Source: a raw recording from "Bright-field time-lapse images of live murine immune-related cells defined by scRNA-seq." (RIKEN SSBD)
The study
Single live mouse cells were filmed, then isolated by an automated cell picker and profiled by single-cell RNA sequencing, which gave each cell its type. One set covers three cell lines (T cell, leukemia, hematopoietic progenitor); the other covers primary blood CD4+ T, CD8+ T and B cells.

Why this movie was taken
It is one of many recordings in a collection that pairs label-free images of single cells with a sequencing-defined type; it was not chosen for any event. This cell was assigned to the T cell line; the three lines were apparently imaged as a mixture (inferred from the file name). Greyscale bright field, one focal plane, Nikon Ti2-E, 20x objective; no reporter, so brightness is optical contrast and depends on focus. 30 frames, 1 min apart, 0 to 29 min. The field is a 32 x 32 µm crop, enlarged 4x from 100 x 100 px (0.08 µm per pixel as shown; true sampling 0.32 µm), with one fixed contrast and no frames dropped or averaged. The crop appears re-centred on the cell in each frame, so travel across the dish cannot be read, and neighbours or debris may shift with the crop. No treatment, stimulus or control is recorded; medium, temperature and substrate are unknown.
Question the movie can be used to ask: what do the outline, size, internal texture and immediate surroundings of this cell look like over 29 min, and which of them, if any, change?

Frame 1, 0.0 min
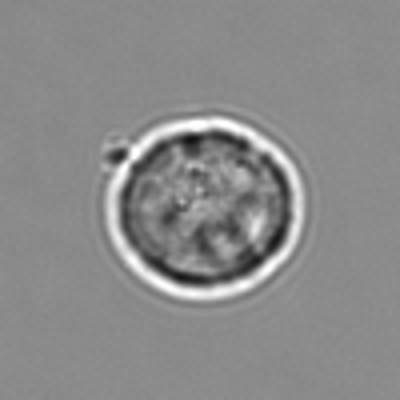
This is a single mouse cell that sequencing later assigned to a T cell line. Cells of this kind are normally a large nucleus inside a thin shell of cytoplasm holding mitochondria, vesicles and other organelles. Beneath the membrane, an actomyosin cortex pulls against internal pressure and keeps an unattached cell round. When T cells polarise, they usually break that symmetry with a protruding front and a trailing uropod. With no stimulus recorded, the movie asks how much the cell's outline, size and interior change by themselves over half an hour.

At the start the cell is rounded and unpolarised, about 14 by 12 µm, with no lamellipodium, uropod or cleavage furrow. That size would suit a growing, cycling line cell better than a small resting lymphocyte. The continuous, sharp rim suggests an intact membrane, and the cell does not look shrunken or heavily blebbed, so it is probably alive. Its interior is mottled with patches and fine granules, probably organelles and nuclear structure overlapping in one focal plane; no nuclear boundary can be traced with confidence, so cell-cycle stage stays open. A body 1–2 µm across touches the rim at one point: a small bleb, a vesicle or stuck debris. Whether it stays with the cell will help separate these.

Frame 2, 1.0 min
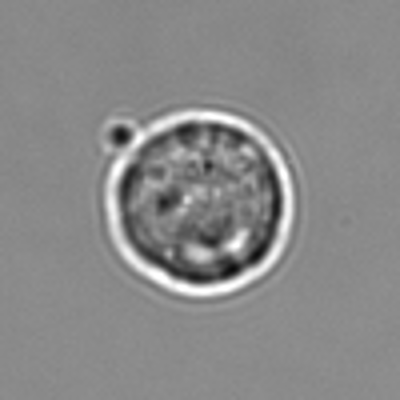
The cell rounds up within this minute: its outline goes from about 14 by 12 µm to nearly circular, about 13 µm across. Because the projected area barely changes, this looks like redistribution rather than swelling or shrinkage. Cortical actomyosin tension may have evened out the outline, but a slightly elongated cell tilting or rolling would give the same result.

The interior is also rearranged. Two bright patches near the lower margin shift clockwise by roughly 30°, while the attached body moves the same way by only about 10° and a dark patch beneath the upper rim hardly moves. The cell is therefore not simply turning rigidly in the plane. Out-of-plane rolling, organelle movement or a focus change could each contribute, and one interval cannot separate them.

The small body stays at the rim, which favours attachment over a chance pass, though a bleb, vesicle and stuck debris all remain possible. No front or uropod has formed.

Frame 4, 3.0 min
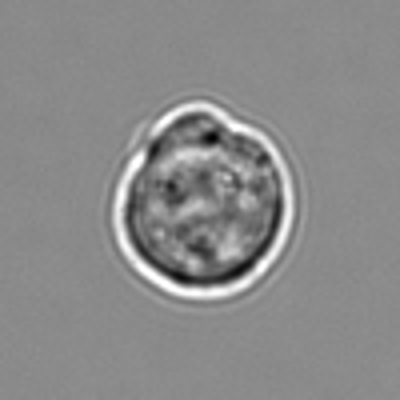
The cell breaks its round symmetry, pushing out a broad lobe about 8 µm wide at its upper pole, which rises a little over 1 µm beyond the round outline. The outline was still nearly round at 2 min, so most of the lobe formed within the following minute. Its mottled interior and dark granule suggest that cytoplasm and organelles fill it, rather than the clear fluid of a fresh bleb. Probably the cortex locally weakened and pressure drove contents outward, or actin assembly pushed the membrane out; bright field cannot distinguish these. The rest of the cell narrows slightly, which fits redistribution. A pale arc, already faint at 2 min, now lies beneath the lobe and may mark the nuclear edge.

The small body, still beside the cell at 2 min, is no longer distinct. It may have detached, been drawn in, or moved over the cell, where a dark spot now sits at the lobe's base. A second, pale body about 2 µm across lies beside the lower-left flank at 2 min only, and leaves no mark on the cell. It is probably an out-of-focus particle or vesicle that the cell passes, unlike the rim body, which has kept its contact. One lobe is not yet stable polarity; persistence would favour a front or uropod, retraction a bleb-like event.

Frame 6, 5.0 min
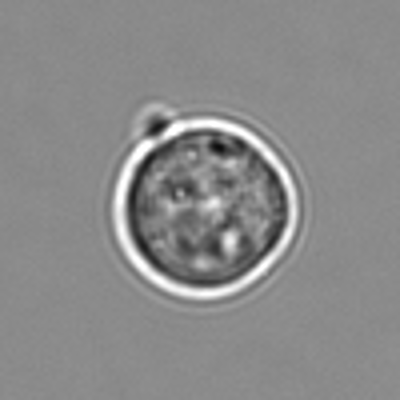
The cell withdraws its lobe and is nearly round again by 5 min. The necks beside the lobe are already gone at 4 min, leaving only a broad shoulder that then flattens. A lifetime of about two minutes is typical of blebs in other cells, where an actomyosin cortex reassembles under the membrane and pulls it back. This favours a transient bleb-like bulge over a stable front or uropod, although a lobe rolling out of the focal plane would look similar. A low, blunt bulge now on the right flank suggests that the cortex is still uneven, but it may be too slight to count as a new protrusion.

The dark granule from the lobe remains just under the upper rim. The pale arc has gone, which weakens its reading as a nuclear edge.

A small body is again outside the rim, where a dark spot sat at the lobe's base. It is probably the earlier body, overlapped by the lobe and then exposed as the lobe withdrew. That argues against loss or uptake and favours attachment.

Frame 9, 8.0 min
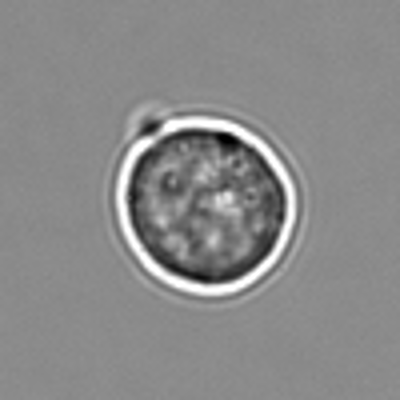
Over these three minutes the cell stays rounded and sends out no second lobe, but it looks slightly smaller, between about 12.4 and 12.8 µm across. At 6 and 8 min its projected area is about a tenth below the start. It may be standing taller or have lost a little volume, although the brighter rim points to a focus shift as well. The blunt corner on its right flank is present at 5 and 6 min, smooths out at 7 min and is back by 8 min. This looks like small local fluctuations in cortical tension, or slight tilting, rather than the start of a front. The large lobe therefore remains a single transient event so far.

Inside, a dark patch persists near the former lobe site, extends inward as a wedge at 6 min, then lies flat against the rim. It may be clustered organelles or a membrane fold left by retraction; bright field cannot tell. It swings about 10° counterclockwise by 7 min and nearly 20° back clockwise by 8 min, while the rim body outside moves only a few degrees. The cortex and the body therefore need not move together, and some rocking of the cell stays possible. A small ring-like structure in the left half also persists, while the bright lower patch fades by 8 min, through organelle movement or small focus shifts. The body's continued presence further supports attachment.

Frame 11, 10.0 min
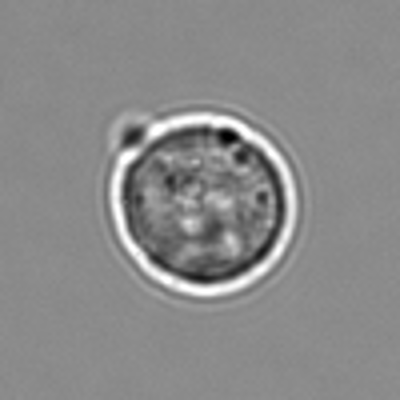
The cell keeps its rounded shape and relaxes its one remaining irregularity. The blunt right corner is gone at 9 min and has not returned by 10 min, which fits passing variation in cortical tension (or slight tilting) better than a developing front. Its projected area recovers about half of the earlier dip, leaving it close to 13 µm across.

Several small granules beneath the upper and right rim keep roughly their places while changing from ringed to solid dark. They are probably discrete organelles, such as vesicles or lipid droplets, moving slightly through focus. In the left half, dark spots replace the ring, perhaps for the same reason. The bright central patches rearrange much more from minute to minute, so the deeper contents may be more mobile, although overlapping structures could exaggerate this.

The upper dark patch and nearby granules rock a few degrees clockwise by 9 min and back by 10 min, when the patch is sharp again at the angle it held at 8 min. The cell may have rocked slightly. The rim body ignores the first swing, then shifts about 10° counterclockwise with the second, so over the two minutes it moves along the surface relative to the patch. It probably slides or pivots on its attachment. Bleb, vesicle and debris all remain possible.

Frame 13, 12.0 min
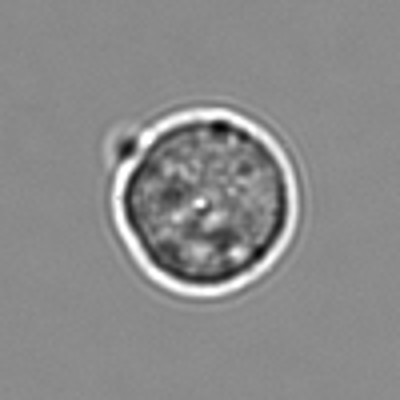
The cell holds its rounded shape and size, about 13 µm across, while its contents keep moving. Its lower-left flank flattens slightly by 12 min, a change as small as the earlier corners, and no front forms.

By 11 min the cell appears to turn slightly as a unit: the upper dark patch, the granule beside it, the bright lower-right droplet and much of the finer texture all shift about 10° counterclockwise. The rim body does not go with them, then makes a similar shift by 12 min while the patch stays. A loosely held body that lags behind the turning surface and then catches up would do this.

The turn does not explain everything. The upper-right granule also moves out against the cortex, and the dark granule near the right rim disappears as a ringed one appears about 2 µm away, further in. This may be one vesicle carried inward, possibly by a motor, or two crossing the focal plane. A small spot near the centre brightens sharply by 12 min, probably a refractile droplet or vesicle coming into focus rather than something newly made. The rim body remains attached.

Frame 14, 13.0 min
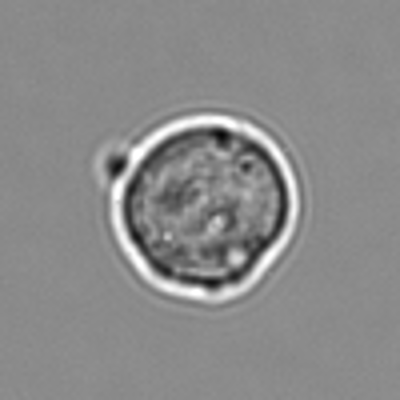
The cell breaks its round outline again, starting a low, broad bulge at its lower pole, away from the first lobe. It is about 7 µm wide and no more than 1 µm high, set off by a shallow dent on its lower-right side and a flattened lower-left flank. Overall width hardly changes, so a local rearrangement of the cortex is likelier than swelling. Probably cortical tension has become uneven, letting internal pressure push out the weaker region; actin-driven protrusion or tilting could look similar.

A pale arc appears just inside the bulge, recalling the one beneath the first lobe. That recurrence ties it more to deformation than to a fixed nuclear edge; it may be an internal boundary or an optical effect of the curved surface.

The bright central spot is lost while the lower-right droplet-like spot persists, which fits movement through focus. The rim body slides about 10° further counterclockwise, but the upper dark patch and the contents as a whole hold their angle. The body therefore moves along the surface by itself here, rather than being carried by a turn of the cell.

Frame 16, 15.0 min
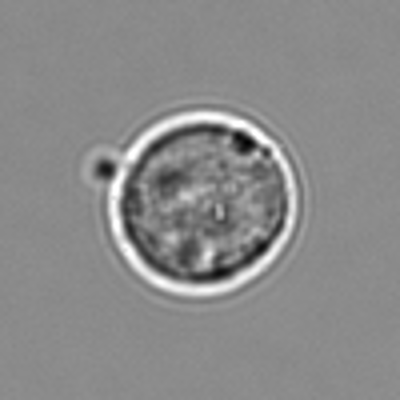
The cell takes back its second bulge. The bulge narrows to a blunt point at 14 min, and by 15 min the lower pole is rounded, leaving a faintly flattened lower-right flank. Like the first lobe, it lasts only a minute or two, so restored cortical tension is more likely than a developing front. The pale arc vanishes with it by 14 min, further tying the arc to deformation.

The cell's contents and cortical landmarks meanwhile appear to turn clockwise. The upper dark patch, the dark area in the left half and probably the bright lower droplet shift the same way by roughly 20–30°, and the fading dent follows. The granule near the upper right instead moves outward against the cortex, so rotation is not the only motion.

The rim body does not follow the turn. It goes slightly counterclockwise and about 0.5 µm outward, so it is probably loosely held or tethered, which fits stuck debris or a vesicle better than a broad-based bleb.

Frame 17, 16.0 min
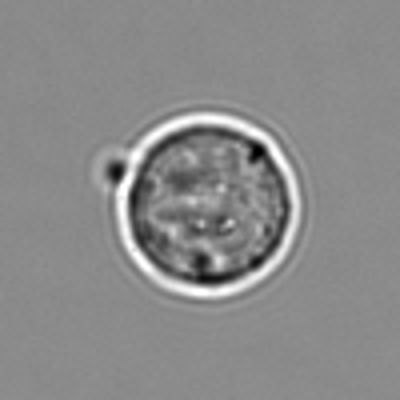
The cell completes its recovery from the second bulge. Its flattened lower-right flank rounds out and the slightly wide outline becomes nearly circular, still about 13 µm across, as expected if cortical tension has evened out. Only a slight corner remains, beside the upper-right dark patch.

The upper patch shifts another 10° or so clockwise, and the dark spot along the lower-right margin moves the same way. However, the bright lower droplet and its dark neighbour go about 0.5 µm in the opposite sense. The earlier clockwise turn of the contents therefore does not continue as one rotation. Cortex and interior may be moving separately, or the cell may be rolling slightly. The upper patch also becomes smaller and its neighbouring granule is no longer distinct, perhaps through overlap. Two bright spots replace one near the centre, more likely droplets or vesicles crossing focus than one splitting.

The rim body returns about 0.5 µm inward to the surface at nearly the same angle. That reversal supports a flexible attachment.

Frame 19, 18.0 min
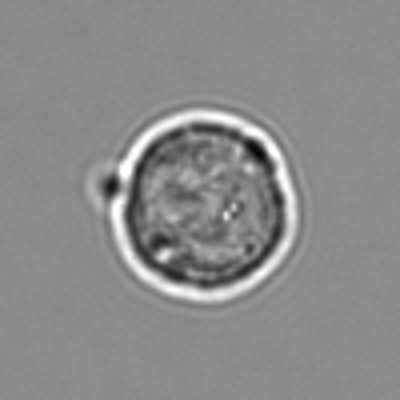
The cell loses its nearly circular outline again between 17 and 18 min. The flank below the upper-right dark patch flattens with a shallow dent, and the lower pole becomes blunt. Overall size hardly changes, so uneven cortical tension is more likely than swelling, although slight tilting could contribute. A pale arc reappears inside the lower pole, as it did with both earlier bulges, strengthening its link to surface deformation.

Inside, the bright lower droplet and its dark neighbour probably move together clockwise around the lower cortex, about 4–5 µm over two minutes. The upper patch stays near its place but flattens along the rim by 18 min, while the rim body slides just under 10° counterclockwise. These opposing movements exclude simple in-plane rotation. Cytoplasmic flow, motor transport or rolling could move the droplet. Near the centre, two bright spots become one, then a closer pair, which fits focus changes better than fusion and division. No front forms.

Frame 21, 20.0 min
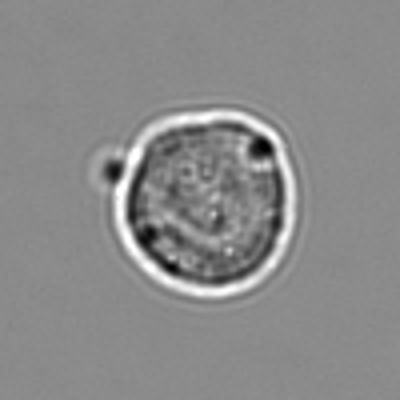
The cell evens out its outline by 19 min, then deforms again by 20 min. Its upper-left flank flattens, with a shallow dent at the upper pole, and a low shoulder swells around the upper-right dark patch. Size barely changes, so this third mild bulge again fits uneven cortical tension, though tilting remains possible. The patch consolidates into a compact body about 2 µm across with a bright lower edge, more like a vesicle or organelle cluster than a thin membrane fold.

Along the lower-left cortex, the bright droplet gives way to a dark streak at 19 min, then two dark spots with fine granules between them. Probably clustered organelles are spreading or crossing focus. A pale curved band now separates this region from the centre. Lying deeper and away from the new shoulder, it could be a nuclear edge, so pale arcs need not all reflect surface deformation.

By 20 min the rim body slides about 10° clockwise, reversing its recent drift, while the patch moves back counterclockwise; in-plane rotation cannot explain both.

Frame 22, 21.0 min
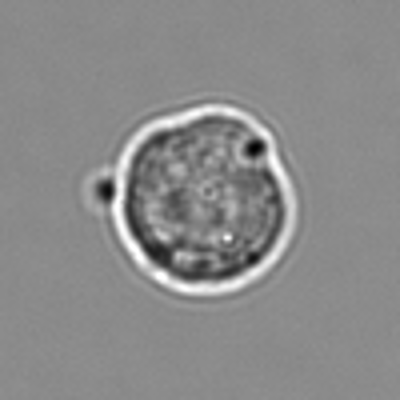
The cell strengthens its third bulge rather than retracting it. The low shoulder becomes a broad upper-right lobe about 8 µm wide and 1 µm high, with a clearer dent on its upper-left side and a new one below the compact dark body. Pressure pushing cytoplasm through a weaker cortical region between firmer flanks is probable, though actin-driven protrusion could look the same. The dark body stays at the lobe's lower corner, about 0.5 µm farther inward, with a pale surround, as expected for a discrete vesicle or organelle cluster.

Most landmarks now shift counterclockwise: the rim body and upper-left dent by about 10–20°, the lower-left dark spots (now one patch) probably similarly, and the dark body only a few degrees. A partial turn or roll is therefore plausible, with deformation or local movement added. The pale band is replaced by a flatter, broken boundary near the lower pole, so its reading as a nuclear edge remains uncertain. A bright droplet above it sharpens, probably by entering focus.

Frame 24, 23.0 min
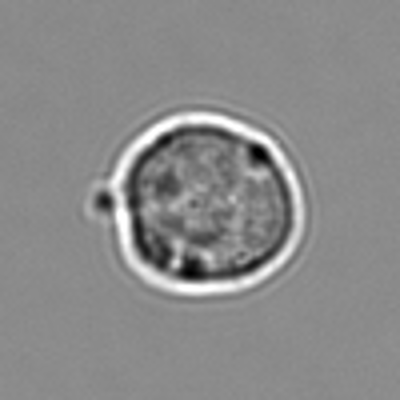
The cell takes back its third bulge within about three minutes of the first shoulder, so it too is short-lived. By 22 min the upper-left dent is gone and the lobe is a flat-topped corner. By 23 min the flank above the dark body is flat and the dent below it has filled out, leaving a fuller right side and a slightly wide outline of much the same size. Restored cortical tension shifting cytoplasm into neighbouring regions is probable, though slight tilting could contribute. A new shallow dent below the rim body suggests tension is still uneven; no front forms.

The dark body keeps its angle but ends against the cortex, so the lobe retracts beside it rather than carrying it away. At the lower left, dark material compacts, then appears as two patches, one near the lower pole; organelles may be separating or crossing focus. The lower droplet dims by 22 min, and a small ringed granule lies farther out by 23 min, possibly the same droplet defocused. The rim body, drifting about 5° counterclockwise, stays attached, whereas a faint speck below the lower pole at 22 min is gone a minute later and is probably passing debris.

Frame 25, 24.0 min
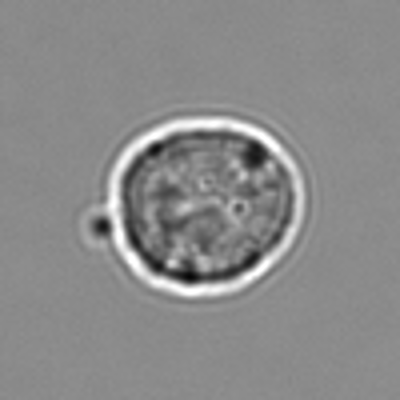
The cell smooths its outline within this minute. The flat flank above the dark body rounds out and the dent below the rim body fills, leaving a slightly wide oval, about 14 by 12.5 µm and of similar area. The dent was therefore brief, and the cortex has probably evened its tension again; slight tilting would look similar. No new bulge or front appears.

The contents hold their orientation while two landmarks drift. The rim body moves nearly 15° counterclockwise and the upper-left spot a little under 10°, but the dark body and the patch near the lower pole keep their angles. The cell has therefore not turned measurably in the plane, and local sliding along the surface is likelier, perhaps with slight rolling. The dark body blurs and extends inward from the cortex.

A ringed granule with a dark core sharpens right of centre, about 1 µm from the earlier bright spot, probably the same vesicle or droplet crossing focus. A pale arc now curves through the centre. With no bulge present, it is probably an internal boundary, perhaps nuclear, but it is too incomplete to identify.

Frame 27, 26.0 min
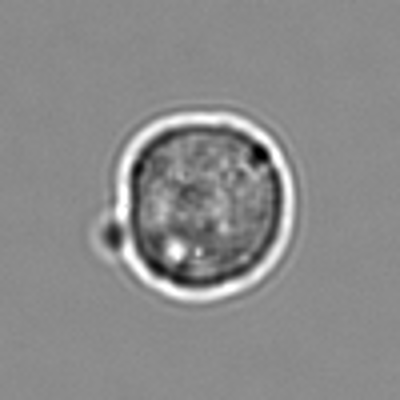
The cell redistributes its contents from a wide oval into a slightly tall one, with little change in projected area. Its long axis lies across the cell at 24 min, on a diagonal at 25 min as two opposite flanks flatten, and nearly upright at 26 min. The outline thus turns by up to 90°, but the landmarks do not: the upper-left spot moves about 20° counterclockwise, the rim body under 10°, and the dark body hardly at all. Shifting cortical tension is therefore likelier than the cell turning in the plane; tilting could add to it. The left flank flattens above the still-attached rim body, and no front forms.

The dark body compacts against the cortex. A bright spot in the lower left grows to about 1.5 µm, probably a vesicle or droplet coming into focus. The ringed granule appears about 1.5 µm farther inward, then is lost. The pale central arc is gone by 25 min, weakening its reading as a nuclear edge.

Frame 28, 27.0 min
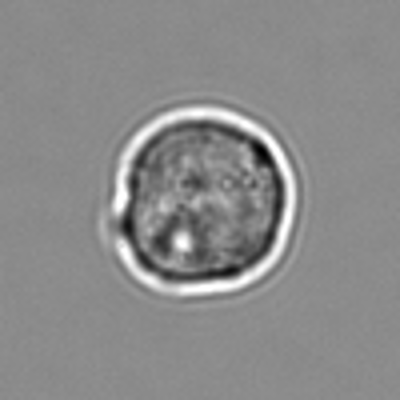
The cell's attached rim body moves inward about 2 µm without changing its angle, from outside the surface to straddling the cell edge, where a dark spot now interrupts the bright rim. A loosely tethered particle or vesicle probably swung over or under the edge, as its overlap and reappearance early in the movie suggest it can. A retracting bleb or the start of uptake would look similar, and one plane cannot separate them; uptake would require the body to stay inside.

The cell itself grows slightly wider and rounder at much the same size, while its lower pole flattens, consistent with continued minor variation in cortical tension. The upper-right dark body stays put but spreads along the cortex, while the upper-left spot fades and probably slides about 15° counterclockwise, so there is still no single in-plane rotation. The large bright droplet persists while its small neighbour is lost and granules sharpen on the right, most likely through focus changes.

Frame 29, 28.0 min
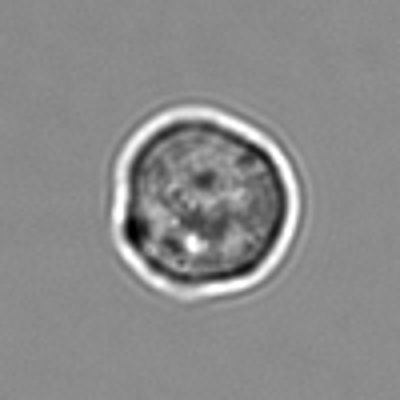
The cell's outline closes over the rim body's former site: its rim is now continuous, and a dark body about 1.5–2 µm across lies just inside, probably the same one moved further inward. Uptake and bleb retraction remain possible, but the opposed movement of other landmarks makes a partial roll attractive. The bright droplet, its dark neighbour and a compacting dark spot near the centre all move about 1 µm away from the rim body's side, while the upper-right dark body leaves the opposite cortex, shifts about 1 µm inward and fades. Rolling would carry one face across and the other back, bringing both edge bodies into the projected outline without uptake. Independent organelle movement or a focus change could add to this.

The flanks beside the upper-right body and below the rim body flatten, leaving weak corners but little change in overall size. Uneven cortical tension, rolling of an imperfect sphere, or both could produce this; no front forms.

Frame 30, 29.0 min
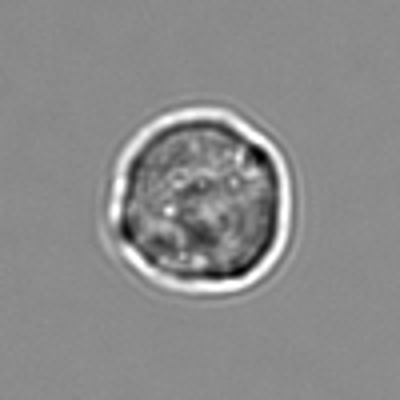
The cell reverses the inward shift of its two edge bodies, which argues against uptake. The rim body moves about 0.5 µm outward and again interrupts the rim, while the upper-right dark body returns nearly 1 µm to the cortex and regains its contrast. The central dark spot also spreads back toward the rim-body side. A small roll back could explain these opposed movements, but the bright droplet dims and probably shifts more than 1 µm toward the lower cortex as a spot to its upper left brightens, so focus changes or independent organelle movement must contribute. New ringed granules near the centre fit that.

The flank above the dark body dents, making a sharper shoulder, and the right side and lower pole flatten, probably through uneven cortical tension. The cell ends much as it began: about 13 µm across, with an intact-looking outline and no front or uropod. Over 29 min it repeatedly deforms and recovers, with much internal rearrangement but no clear growth, division or lasting polarity.

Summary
The cell behaves as a pressurised, rounded T-line cell whose actomyosin cortex probably balances internal pressure. No actin, myosin or tension was measured, so that mechanism comes from other cells. It starts as a 14 by 12.5 µm oval, becomes nearly circular by 1 min, then repeatedly deforms and recovers at about 13 µm across. Three transient bulges appear: at the upper pole by 3 min, the lower pole at 13 min, and beside a dark body at the upper right at 20–21 min. Each recovers within about three minutes, as expected of bleb-like weakening and repair; in other cells blebs retract over 1–2 min [PMC4632591]. The outline shifts from wide to tall between 24 and 26 min, and shoulders return at 28–29 min.

Granules and droplet-like bodies keep rearranging through transport, flow, rolling or focus changes, and at times the contents and cortex turn together, about 10° at 10–11 min and about 35° the other way at 13–17 min. A small body stays associated with the surface, overlaps the cell at 3–4 and 27–28 min and partly re-emerges at 29 min. No division, death or lasting polarity is seen.

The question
The movie answers this partly. Outline clearly changes, reversibly (3–5, 13–16, 20–24 and 24–26 min). Projected size stays near 13 µm, with a dip of about a tenth in area at 6 and 8 min that recovers by 11 min. A brighter rim then suggests that focus contributes, and volume is unmeasured. Texture changes throughout, clearly when comparing 0, 10, 16, 24 and 29 min; one plane cannot separate organelle movement from rolling or focus, and no nucleus is identified. In the surroundings, the rim body is the only lasting companion, and its position changes (0, 10, 16, 24, 27–29 min); a pale body at 2 min and a speck at 22 min each show for one frame. Three other T-line cells in the collection also corner or bulge, two of them more strongly, while one leukemia cell keeps a front and a tail throughout. Lasting polarity would therefore have been visible here, but so few cells cannot show whether these behaviours mark a T line. Re-centring hides migration, and minute intervals miss how bulges form.

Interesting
1. The rim body does not follow the cell. Until 8 min it and the upper dark patch both drift clockwise overall, by 25–30°. From 10 to 29 min it travels about 65° counterclockwise, while the dark body ends about 30° clockwise. Nearly all of the dark body's net shift falls at 13–17 min, when contents and cortex turn with it, so it mostly records a partial turn of the cell. The rim body moves mainly at 10–14 and 18–25 min. A loose tether sliding on the surface is likely; membrane flow or out-of-plane rolling could also do this. The separation is fairly certain if the dark body is one object, the cause is not. Surface beads, labelled actin and fast z-stacks would test it.

2. Corners and shoulders recur beside the dark body (16, 20–23, 28–29 min). It may mark a mechanically distinct cortical site, or simply overlap it by chance; corners also form elsewhere on this cell and on T-line cells with no such obvious body. Confidence is low. Organelle, myosin and membrane labels, with myosin inhibition, would test this.

3. The rim body's inward excursion and partial return (27–29 min) suggest a flexible tether or slight rolling more than uptake. Its similar disappearance and return at 3–5 min supports this. Confidence is moderate. Confocal stacks with a membrane dye would separate these and show whether it is a bleb, vesicle or debris.

